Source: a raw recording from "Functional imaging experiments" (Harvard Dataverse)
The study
Two-photon imaging of one mushroom body output neuron type (MBON03, MBON04 or MBON22) in 27 tethered Drosophila, each recorded in five 5-minute trials: alone, before, during, and 1 h and 2 h after a second fly enters the arena. Flies were single- or group-housed (inferred from file labels); some met no second fly.

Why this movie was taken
It is trial 1, the alone control, about 10 min after mounting, of a group-housed adult female, head-fixed on an air-supported ball. MBON04 (beta'2mp-bilateral) neurites express GCaMP6s and tdTomato. Three panels show one field: top, green, GCaMP6s (calcium); middle, GCaMP6s dF/F, black (0 or less) through purple and orange to pale yellow (1.5 or more), F0 being each pixel's 20th percentile; bottom, magenta, tdTomato, a calcium-insensitive marker. Single plane, 0.311 µm/pixel, orientation unknown; 300 frames 1.00 s apart (0 to 300.6 s), each the mean of 8 raw frames, rigidly aligned and smoothed. Exposed edges are filled by reflection. Drift, deformation and bleaching are uncorrected, so changes shared with tdTomato may not be calcium. The authors excluded the first minute because of possible laser-onset effects. No timed stimulus; walking is not shown. The recording was not selected for its content.

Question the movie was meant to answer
Does MBON04 calcium change over five minutes with no second fly present, where and when, and is any change absent from tdTomato?

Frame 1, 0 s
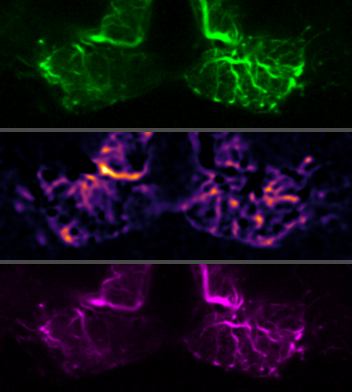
MBON04 neurons are an output channel of the mushroom body. In other work, each neuron extends sparse dendrites in the β'2mp compartment of the medial lobe and dense axons on both sides of the brain, and is glutamatergic (PMC4273437). The dendrites read out α'/β' Kenyon cells, and in one connectome many γ Kenyon cells too (PMC7909955), carrying odour and other sensory context, while PAM dopaminergic neurons adjust those synapses with experience. This trial asks how much MBON04 calcium fluctuates in a solitary fly, as the baseline for later social encounters.

The neurites form paired territories flanking an almost unlabelled midline: thick, smooth processes lead toward two lobed fields of finer, beaded branches. Which parts are dendrite or axon cannot be settled from this plane, but dense fields on both sides could be largely axonal, each holding branches of both neurons. One field resolves into crisp branches and the other looks dimmer and more diffuse in GCaMP6s and tdTomato alike, so this difference probably reflects depth or expression rather than activity.

GCaMP6s already sits above its own baseline in patches, reaching the top of the scale along the transverse process above the dimmer field, while the opposite thick trunk is at or below baseline. This could be calcium, but high patches beside dark ones also suit displaced neurites, and laser-onset effects are possible; only tdTomato's time course can separate these.

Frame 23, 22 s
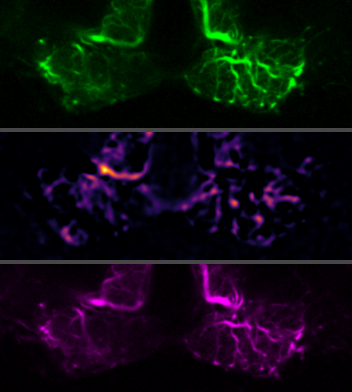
MBON04 calcium probably relaxes over these 22 s, mostly within the first 12 s. Relative to tdTomato, GCaMP6s falls about a tenth in the fine branches of both neurite fields, while the thick trunk stays level. tdTomato dims by several percent in the same branches, too little to account for the fall. A steady trunk argues against simple uniform GCaMP6s bleaching, but does not exclude it. Because this is the excluded first minute, a response to laser onset remains possible. Several branches of the sharper field also brighten at about 4 s and are lower by 7 s; tdTomato brightens with them by nearly as much, so that ripple is mostly displacement.

The hot spots keep nearly the same positions, and the transverse process stays high beside a thick trunk still at or below baseline. That fixed mosaic favours displacement relative to the later baseline over localized activity. A faint band spanning the midline also persists, possibly a crossing neurite, though its low baseline exaggerates small changes.

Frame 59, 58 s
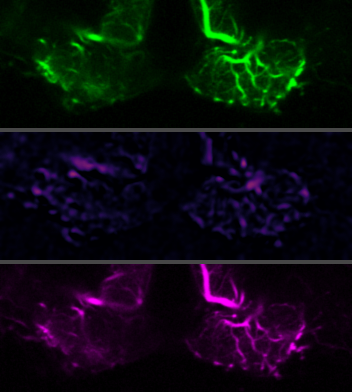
MBON04 calcium probably dips sharply and rebounds on both sides before brain movement changes which neurites are sampled. After smaller fluctuations, GCaMP6s relative to tdTomato falls about 12% in the fine branches of both fields between 42 and 47 s, then regains about 15% within 3 s. tdTomato keeps almost the same structure through the trough and recovery, and the thick trunk changes little. Displacement or bleaching would not do this, so a brief loss of excitation or added inhibition interrupting ongoing activity is likely. Both fields move together, which shared input to the two neurons could explain; since each MBON04 reportedly sends axons to both sides (PMC4273437), one neuron's dip could also appear in both. This is still the excluded first minute. From 51 to 58 s the signal slides down again by about 6%.

Between 52 and 58 s the brain shifts or deforms. In both GCaMP6s and tdTomato, the transverse process blurs, the opposite trunk strengthens and different branches come into focus in the sharper field. The old hot spots and midline band vanish together, which supports displacement as the source of that mosaic rather than localized calcium. What remains is a weak, widespread elevation along branches on both sides, above the 47 s trough.

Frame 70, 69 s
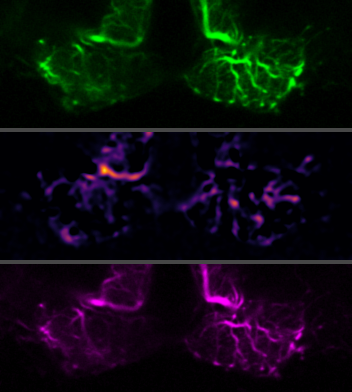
MBON04 calcium probably dips and rebounds on both sides again, before the brain moves back toward its earlier position. The widespread elevation at 58 s drains away to a trough at 63 s, a fall of about 9% relative to tdTomato, and then fine branches on both sides regain about 13 to 15% by 66 to 67 s. tdTomato shows nearly the same structure at 58, 63 and 66 s, and the thick trunk hardly takes part, so neither movement nor bleaching accounts for it. Repeating the 47 s dip outside the first minute, it suggests ongoing activity that is interrupted for a few seconds by inhibition or loss of drive.

Most of the stronger pattern at 69 s instead reflects which MBON04 neurites are sampled. Between 67 and 69 s the transverse process reappears as a continuous curve in GCaMP6s and tdTomato alike, a descending branch sharpens in the dimmer field's tdTomato, and branches of the opposite field change together in both channels. The old hot spots and midline band return with them, after waxing and waning from 60 s. This recurrence strengthens the displacement explanation for the mosaic. Beneath it, calcium stays near its recovered level in the sharper field and eases slightly in the dimmer one.

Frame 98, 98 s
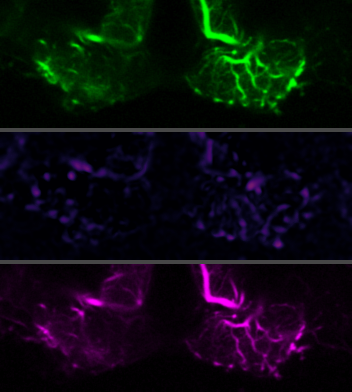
MBON04 calcium probably ebbs through most of this interval and begins to recover at its end, beneath a brain that drifts and then shifts. In the dimmer field, GCaMP6s relative to tdTomato sinks by about a tenth from 69 to 95 s. The sharper field is less regular: it dips about 6% by 74 s, recovers by 76 to 78 s, and reaches its low at 96 s. By 98 s both sides have regained about 6 to 7%. tdTomato changes too little to explain the ebb, and bleaching alone would not give the recoveries, so reduced drive or added inhibition is likely. The brief recovery at 78 s is much weaker in the dimmer field, so the two fields are not always locked together.

Displacement still shapes the pattern. The mosaic stays in place from 69 to 92 s but weakens unevenly, and the dimmer field's descending branch gradually fades in tdTomato too, which suggests slow focal drift. Between 92 and 98 s the transverse process blurs and the opposite trunk strengthens in both channels, while the old hot spots and midline band disappear. This second exchange between similar views points to reversible brain movement, perhaps from the fly's own body movements, though behaviour is not shown. The weak, patchy elevation on both sides at 98 s is therefore ambiguous; part of it lies along the trunk, where tdTomato also strengthened.

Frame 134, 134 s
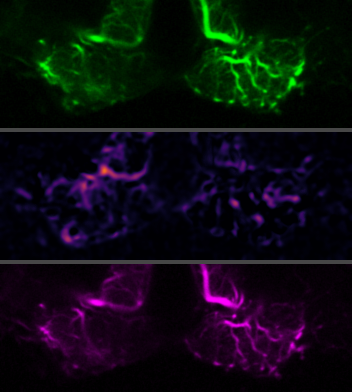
MBON04 calcium probably builds on both sides while the brain shifts back and forth beneath it. Relative to tdTomato, GCaMP6s in fine branches rises by 107 s about 10% in the dimmer field and 5% in the sharper one, eases, then climbs to a broad high at 130 to 132 s, about 15% and 10% above 98 s. By 134 s it is only slightly lower. tdTomato shows no such rise, and the climb continues through several changes of view, so stronger input or released inhibition is likely. Faster tdTomato bleaching could add a little to so slow a rise. The faint rise in the sharper field's fine branches at 104 s, weaker by 110 s, belongs to this fluctuation.

The bright patches themselves mostly follow position. In GCaMP6s dF/F, spots along the dimmer field's outer border and the outer end of the transverse process are high at 116 and 128 s. At 104, 110 and most strongly 134 s, those spots weaken while the inner transverse process and nearby branches rise, with 122 s in between. tdTomato agrees at 134 s: the transverse process becomes more continuous and the dimmer field's descending branch reappears. The opposite trunk stays strong, so this is probably only a partial return toward the 69 s view. The patchy elevation at 98 s, which I left ambiguous, now looks mostly positional because its spots recur at 116 and 128 s.

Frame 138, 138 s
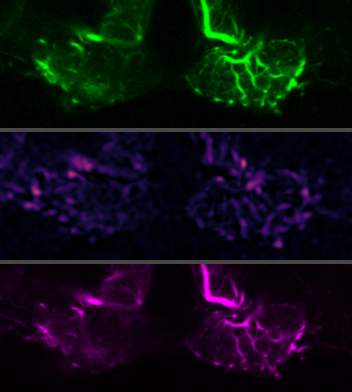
The brain probably rocks over a range of nearby positions, with large steps inside a second, so MBON04's changing pattern mostly reports which neurites lie in the plane. In GCaMP6s, the inner transverse process is high at 134 s and weakens at 135 s. By 136 s the outer end and border spots rise, by 137 s the inner process partly returns, and by 138 s the outer pattern is clearest. tdTomato takes the same steps, passing through intermediate views at 135 to 137 s; by 138 s the descending branch has largely gone from the dimmer field and the inner transverse process has blurred. The alternation noted from 104 to 134 s is therefore probably fast rocking sampled sparsely, perhaps driven by the fly's own movements.

Calcium beneath this stays close to the high level it reached at 130 to 132 s. A weak, diffuse elevation of fine branches in both fields becomes visible from 135 s, but GCaMP6s relative to tdTomato changes by only a few percent, so it is probably the already raised calcium seen from a new position rather than fresh input.

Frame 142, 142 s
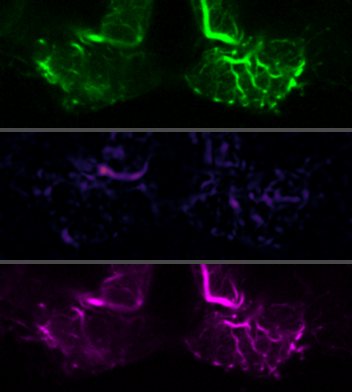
The brain probably rocks back toward its 134 s position, first slightly and then abruptly, while MBON04 calcium starts to fall from its earlier high. From 138 to 141 s the outer-border spots and the outer end of the transverse process persist but weaken in GCaMP6s dF/F, while the lower edge of the inner process is already rising at 139 s. Between 141 and 142 s the outer spots collapse and the inner process stands out as a continuous curve. tdTomato agrees: the same curve sharpens and the descending branch returns to the dimmer field.

The diffuse elevation in fine branches fades mainly in the dimmer field by 140 s, lasts longer in the sharper field, then drops on both sides with the shift. Relative to tdTomato, GCaMP6s falls about 6% in the dimmer field across the interval. The sharper field holds up to 141 s and loses only a few percent at 142 s. The dimmer field's decline over seconds suits clearing calcium; the delay between sides suggests that the two fields do not receive identical drive, although each could contain axons of both neurons.

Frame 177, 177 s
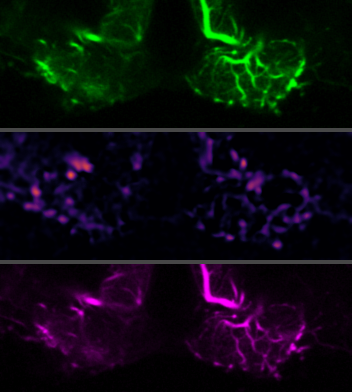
MBON04 calcium probably sinks, then recovers on both sides, while brain rocking continues to set the largest apparent changes. By 144 s GCaMP6s relative to tdTomato has lost a further 3% or so on both sides. A small bilateral rise follows at 147 to 148 s, about 5%, partly accompanied by slightly brighter tdTomato. The dimmer field then stays low from 150 to 160 s. Between about 160 and 163 s both fields regain roughly 8%; comparison of closely matched tdTomato views at 157 and 164 s still leaves 6 to 7%, so movement alone does not explain it. The dimmer field dips again at 167 s and recovers by 177 s, while the sharper field eases slightly.

The bright patches follow which neurites lie in the plane. In GCaMP6s dF/F, the inner transverse process is high at 142 and 148 s, gives way to the outer-border spots at 154 s, shares the pattern with them at 159 s, returns at 165 s, and is replaced again by 171 to 177 s. By 177 s the inner process and the dimmer field's descending branch have faded in tdTomato too, supporting displacement. The stronger mosaic at 177 s closely repeats that at 154 s, so it is probably mostly positional.

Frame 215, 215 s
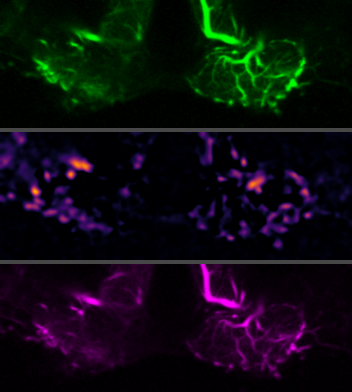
MBON04 calcium probably rises briefly on both sides, and then again, while the brain lies mostly near its outer-spot position. From 193 to 197 s, GCaMP6s relative to tdTomato climbs about 9% in the dimmer field and 4% in the sharper one, and is back down by 200 s. A second rise by 203 s is stronger in the sharper field, about 9%, and weaker in the dimmer one. It then fades unevenly over some 10 s: in closely matched tdTomato views, 213 s is 9% and 6% lower than 203 s. These rises and fades over seconds suit GCaMP6s calcium transients, and the changing balance between fields suggests input that is shared but not identical.

Movement explains the rest. At 183 s the GCaMP6s dF/F spots weaken and the inner transverse process appears as a faint curve, a mixed state. By 190 s the outer-border spots are at their strongest and they dominate to 215 s, apart from a one-second return toward the inner-process view at 193 s. The dimmer field's tdTomato also shifts: its faint descending branch is nearly lost by 215 s, suggesting displacement a little beyond that at 177 s. The diffuse elevation of fine neurites at 196 s belongs to the first calcium rise.

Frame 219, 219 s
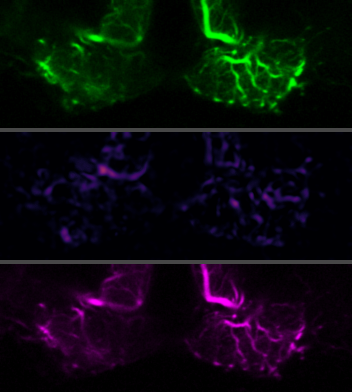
The brain probably leaves the outer-spot position in a stuttering return, so most of MBON04's changing pattern is neurite sampling. The outer spots in GCaMP6s dF/F fall sharply by 216 s as the inner transverse process faintly appears and then strengthens at 217 s. At 218 s the exchange partly reverses, and by 219 s the outer spots have collapsed while the inner process is clearest. tdTomato agrees: at 219 s the inner process is more continuous, the dimmer field's descending branch is back, and the sharper field's branches have changed in both channels. Opposite changes in neighbouring segments within a second do not suit GCaMP6s decay, which takes seconds.

Fine branches of the sharper field become faintly elevated as the outer spots weaken at 216 to 218 s. There GCaMP6s rises about 6% relative to tdTomato by 219 s, with only about 2% in the dimmer field, so a modest calcium increase, mainly on one side, probably accompanies the shift. Because it coincides with movement, it is less secure than the bilateral rise at 197 s.

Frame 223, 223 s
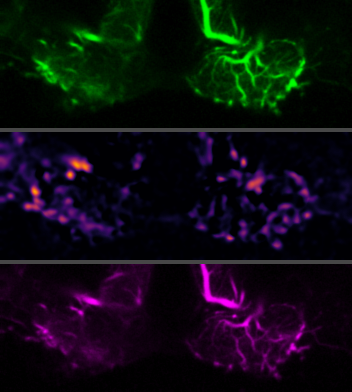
The brain probably swings back toward its outer-spot position in two steps, so MBON04's apparent rise here is mostly displacement. Between 219 and 220 s the inner transverse process drops out of GCaMP6s dF/F while the outer-border spots return; tdTomato also loses the dimmer field's descending branch and the continuous inner process by 223 s.

The mosaic then holds nearly still from 220 to 222 s before rising within a second at 223 s on both sides. The outer spots, the dimmer field's diffuse lower band and the sharper field's branch junction all strengthen together, as neuron-wide calcium might do. However, tdTomato makes the same step: its outer spots brighten relative to the inner process by about as much as GCaMP6s. Relative to tdTomato, GCaMP6s gains only about 4% in the dimmer field's fine branches and nothing in the sharper field's. The brain has therefore moved further in the same direction, with at most a small one-sided calcium rise.

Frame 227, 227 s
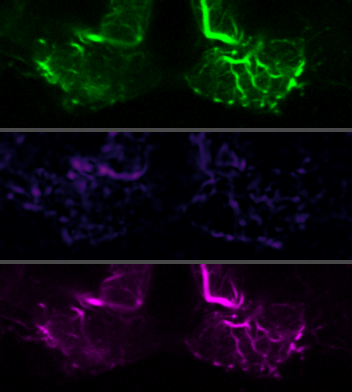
The brain probably steps back in a stuttering way, again exchanging the MBON04 neurites in view. By 224 s the outer spots and the dimmer field's lower band collapse in GCaMP6s dF/F while the inner transverse process appears, an exchange too fast and too opposed for GCaMP6s clearance. The outer spots partly recover at 225 to 226 s as the inner process weakens, then the inner process dominates at 227 s. tdTomato agrees by 227 s: the inner process is more continuous, the dimmer field's descending branch returns, and the branch rising from the sharper field's junction fades in both channels. The peak at 223 s was therefore a larger excursion of the same movement.

A faint, diffuse elevation of the dimmer field's fine neurites at 224 s fades by 227 s. Relative to tdTomato, GCaMP6s stays up to 225 s and then falls about 4% there and 2% in the sharper field. Calcium may ease slightly, but a change this small, made during movement, is uncertain.

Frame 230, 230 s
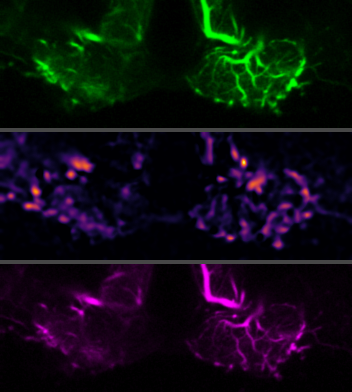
MBON04 calcium probably rises on both sides as the brain swings back to its outer-spot position over about three seconds. The swing brings a different set of neurites into the plane: in GCaMP6s dF/F, the inner transverse process persists at 228 s as the outer spots begin to rise, then drops out by 229 s. By 230 s tdTomato agrees: the inner process and the dimmer field's descending branch have faded, the branch rising from the sharper field's junction has strengthened, and a thin neurite leaving that field's outer border appears in both channels.

From 229 to 230 s, the new mosaic mostly intensifies in place on both sides, including fine branches, the junction and outer spots. Part of this is the deepening shift, because tdTomato's outer spots strengthen too. But from 227 to 230 s GCaMP6s also gains about 5% in the dimmer field's fine branches and 8% in the sharper field's relative to tdTomato. Modest input reaching both fields probably adds to the movement, although a rise made during a swing is weaker evidence than one seen while tdTomato holds still.

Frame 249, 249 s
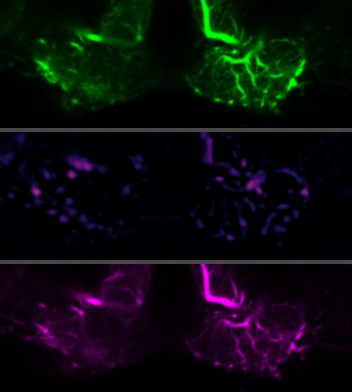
MBON04 calcium probably fluctuates on both sides here, because the signal falls and recovers while tdTomato's structure barely changes. From 230 to 232 s GCaMP6s drops about 6% relative to tdTomato in both fields, with the two tdTomato views nearly identical. The seconds-long, in-place fade expected after a calcium rise at 230 s is thus present. The dimmer field recovers by 233 s, but the sharper field stays low to 235 s and recovers at 237 s. By 243 s the dimmer field has eased again while the sharper field stays high. The strongest spots in dF/F also respond to small shifts, so their rise at 239 s is partly positional.

At 246 s, fine neurites fill in diffusely across both fields, especially the sharper one, while many spots and the branch junction weaken. The inner process faintly appears, showing a partial shift, but the sharper field's calcium is also high. Then both sides fall together: by 249 s the diffuse signal is gone and GCaMP6s is about 8% lower relative to tdTomato than at 245 s in a closely matched view. Movement explains little of this drop, so a brief pause in activity, like those at 47 and 63 s, is likely.

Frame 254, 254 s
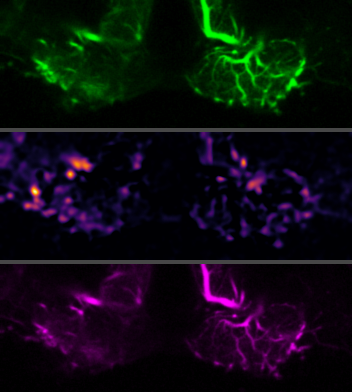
MBON04 calcium probably recovers on both sides from the low at 249 s, while the brain makes a one-second swing deeper into its outer-spot position. Between 249 and 250 s the GCaMP6s dF/F mosaic rises on both sides, including the outer spots, the dimmer field's lower band and the sharper field's branch junction. tdTomato's outer spots also strengthen sharply at 250 s and ease at 251 s, so the sudden jump and the easing are largely displacement.

Relative to tdTomato, the change is slower. GCaMP6s in the sharper field's fine branches gains about 6% by 251 s and then levels off, while the dimmer field climbs steadily to about 12% above its low by 254 s. A bilateral recovery over seconds after the drop at 249 s suits returning drive or released inhibition rather than movement. The dimmer field's spots climb again from 251 to 254 s and a spot beside the opposite trunk's tip strengthens, while the sharper field's junction stays below its 250 s level; small displacement probably adds to that unevenness. By 254 s the thin neurite leaving the sharper field's outer border is more visible, and the inner transverse process is less continuous in tdTomato.

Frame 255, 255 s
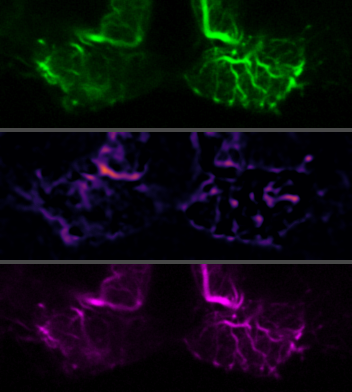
The brain probably snaps back to its inner-process position within a second, so this abrupt change again reflects which MBON04 neurites lie in the plane. The outer spots and the dimmer field's diffuse lower band collapse in GCaMP6s dF/F, while the inner transverse process and a neurite rising from it appear as continuous curves. tdTomato makes the same exchange: both curves sharpen and the descending branch returns. In the sharper field, the branch rising from the junction fades and a side branch toward the outer border strengthens in both channels, so both sides of the brain shift together.

A weak elevation also traces the outer and lower margins of the dimmer field and the lower margin of the sharper one. Modest calcium there is possible, but thin outlines that appear with the jump better suit displaced edges than input spreading through the branches. Relative to tdTomato, GCaMP6s in the fine branches falls only slightly on one side and rises slightly on the other, so calcium does not drive this exchange.

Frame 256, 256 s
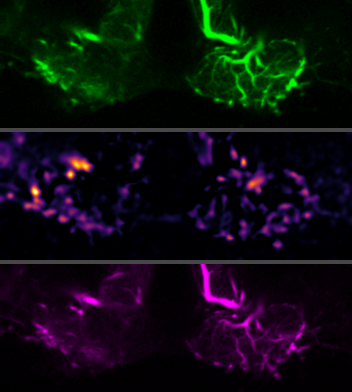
The brain probably swings straight back to its outer-spot position, so the inner-process view at 255 s was a brief excursion and MBON04 again shows resampled neurites rather than a calcium event. In GCaMP6s dF/F, the inner transverse process drops to baseline within a second while its outer end, the outer-border spots and the sharper field's branch junction rise to high values. tdTomato makes the same exchange: only the outer end of the process stays bright, the descending branch is lost, the branch rising from the junction returns, and the thin neurite beyond the sharper field's outer border reappears.

The dimmer field's lower band and many fine branches on both sides are also elevated, and a very faint band reaches across the midline. Calcium input shared by both neurons could contribute, but all of this arrives with the jump. Only a fade over seconds while tdTomato holds still would favour activity.

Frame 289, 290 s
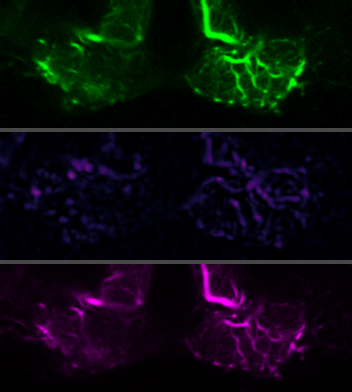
MBON04 calcium probably dips modestly and recovers here, while the brain rocks repeatedly around its outer-spot position. In GCaMP6s dF/F, the mosaic fades on both sides at 261 s, recovers by 273 s, eases at 278 s and is high again at 284 s. tdTomato shows that much of this is movement: its outer spots weaken and a trace of the inner transverse process returns from about 258 to 263 s, jump at 264 s, fall back at 265 s, and reach deep excursions at 271, 279 and 281 s. Beneath these jumps, GCaMP6s relative to tdTomato slides about 4 to 5% in both fields by 262 to 265 s and recovers by 273 s. A closely matched pair of views at 266 and 273 s still differs by about 6%. A slow, weak lull in activity is therefore plausible.

By 290 s the brain has moved partway back: the inner process becomes more continuous in both channels while weak outer spots remain. Fine branches of the sharper field are faintly elevated, and calcium there holds its high level, whereas the dimmer field drops about 5% from 288 s. An intermediate position would lift both sets of neurites above their low baselines, so it probably contributes to the diffuse look too.

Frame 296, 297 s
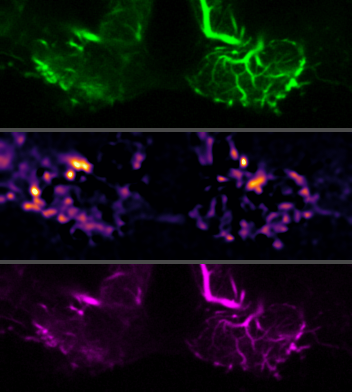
The brain probably rocks once more through its range and ends in its deepest outer-spot excursion, so MBON04's strongest apparent calcium rise here is again mostly resampled neurites. In GCaMP6s dF/F, the outer spots climb through 291 to 292 s as the inner transverse process drops out. By 294 s they have weakened and the inner process is back, then they rebuild in steps to their peak at 297 s. tdTomato agrees at 297 s: the inner process is nearly lost, the branch rising from the sharper field's junction strengthens, and the thin neurite beyond its outer border reappears.

The dF/F climb from 295 to 297 s involves both sides, but the inner process and many neurites between the spots fall to or below baseline as the spots rise, which neuron-wide calcium would not do. Relative to tdTomato, GCaMP6s in the sharper field's fine branches does not rise. In the dimmer field it gains about 9% from 291 to 297 s, so some calcium increase there is possible, though part coincides with the final excursion. A faint midline band returns too, as at 256 s. The clearer calcium changes remain those at 47, 63 and 249 s, when both fields fell and recovered relative to tdTomato.

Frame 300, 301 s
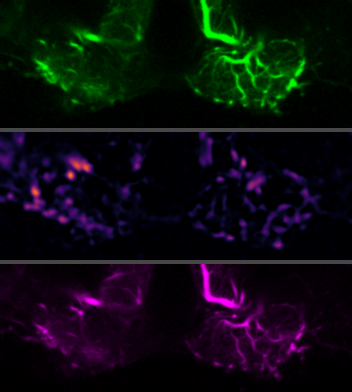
The brain probably eases partway back from its deep excursion, so the sharp fall in MBON04's pattern at the end of the trial is mostly movement. In GCaMP6s dF/F, the mosaic falls on both sides by 298 s, reaches its low at 299 s, then partly recovers in the same places by 301 s. The midline band nearly disappears. tdTomato's outer spots fall and partly recover in step, the inner transverse process becomes slightly more continuous and the branch rising from the sharper field's junction fades, as in earlier partial returns.

Relative to tdTomato, GCaMP6s loses about 5% in the dimmer field's fine branches by 299 s and does not change in the sharper field. A small calcium decline on one side is possible. Across five solitary minutes, brain movement produces the brightest patches, but weaker calcium fluctuations of about 5 to 15% run beneath it in the fine branches, often on both sides. The firmest are the falls and recoveries around 47, 63 and 249 s, which closely matched tdTomato views do not share; the first lies in the excluded minute.

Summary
MBON04 neurons carry mushroom body output. In other work, each has sparse dendrites in β'2mp and dense axons on both sides of the brain (PMC4273437), and receives α'/β' and many γ Kenyon-cell inputs (PMC7909955). Here, paired MBON04 territories flank the midline. Two processes overlap: brain movement produces the brightest dF/F patches, and weaker calcium fluctuations run through the fine branches beneath them.

From 0 to 22 s, GCaMP6s relative to tdTomato falls about a tenth in both fields, possibly a laser-onset response. It then dips and rebounds on both sides around 47 s and again around 63 s, ebbs to about 96 s, rises to a high at 130 to 137 s, and falls by 144 s. Smaller rises follow at 163, 197 and 203 s, and a short dip at 249 s recovers within about five seconds.

Meanwhile the brain drifts from an inner-process view, in which the transverse process is continuous, toward an outer-spot view. Rocking on top of this drift often moves it within a second (142, 193, 219, 255 and 297 s). At 301 s the mosaic closely resembles that at 254 s.

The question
Yes, modestly. Without a second fly, MBON04 calcium probably changes by about 5 to 15% over seconds to tens of seconds, mainly in fine branches of both fields and hardly in the thick trunk. The clearest changes absent from tdTomato are the falls and recoveries around 47 s (about 12% down, 15% up), 63 s (about 9% down, 13 to 15% up) and 249 s (about 8% down). In each, closely matched tdTomato views differ in GCaMP6s. The first lies in the excluded minute. The slower rise to 130 s and fall by 144 s, and the rises at 197 and 203 s, are also likely.

The hot patches are not such evidence. The inner transverse process is high at 0, 134 and 219 s, and outer spots at 254 and 301 s, but tdTomato gains and loses the same structures. The brightenings at 4, 223 and 297 s are likewise mostly displacement. tdTomato bleaches more than GCaMP6s, so the slow rise of their ratio after about 150 s is not interpretable. Residual depth effects and non-calcium influences on GCaMP6s, such as pH, are not excluded.

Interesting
1. MBON04 calcium shows brief bilateral dips followed by rapid recovery. This suggests ongoing activity that is interrupted, perhaps by loss of Kenyon-cell drive or by inhibition; other MBONs, including MBON01, MBON29 and MBON30, contact MBON04 axons in the connectome (PMC7909955). I am fairly confident of the dips, but not of their cause. Recording membrane voltage, or silencing each input while imaging GCaMP6s with tdTomato, would test this; a calcium-insensitive green control would exclude optical causes.

2. The two fields usually fluctuate together, but not always equally (78, 141 and 203 s). Shared input could coordinate the two neurons, or one neuron's bilateral axons could appear on both sides. Labelling a single MBON04 would separate these.

3. The brain rocks over a continuous range rather than between two fixed positions, and both sides shift together. Posture, proboscis movements or muscle contractions could drive it. I am confident of the movement, but not its cause. Synchronized behaviour video and fast volumetric imaging would test this, and would show whether the calcium dips accompany behaviour.

4. Faint midline bands at 0 s and at 256 and 297 s lie about 3 µm apart and come and go with brain position in tdTomato too, so they are probably different structures or tissue edges entering the plane, not activity. A MBON04 commissural neurite is possible; a high-resolution stack would show whether one crosses.

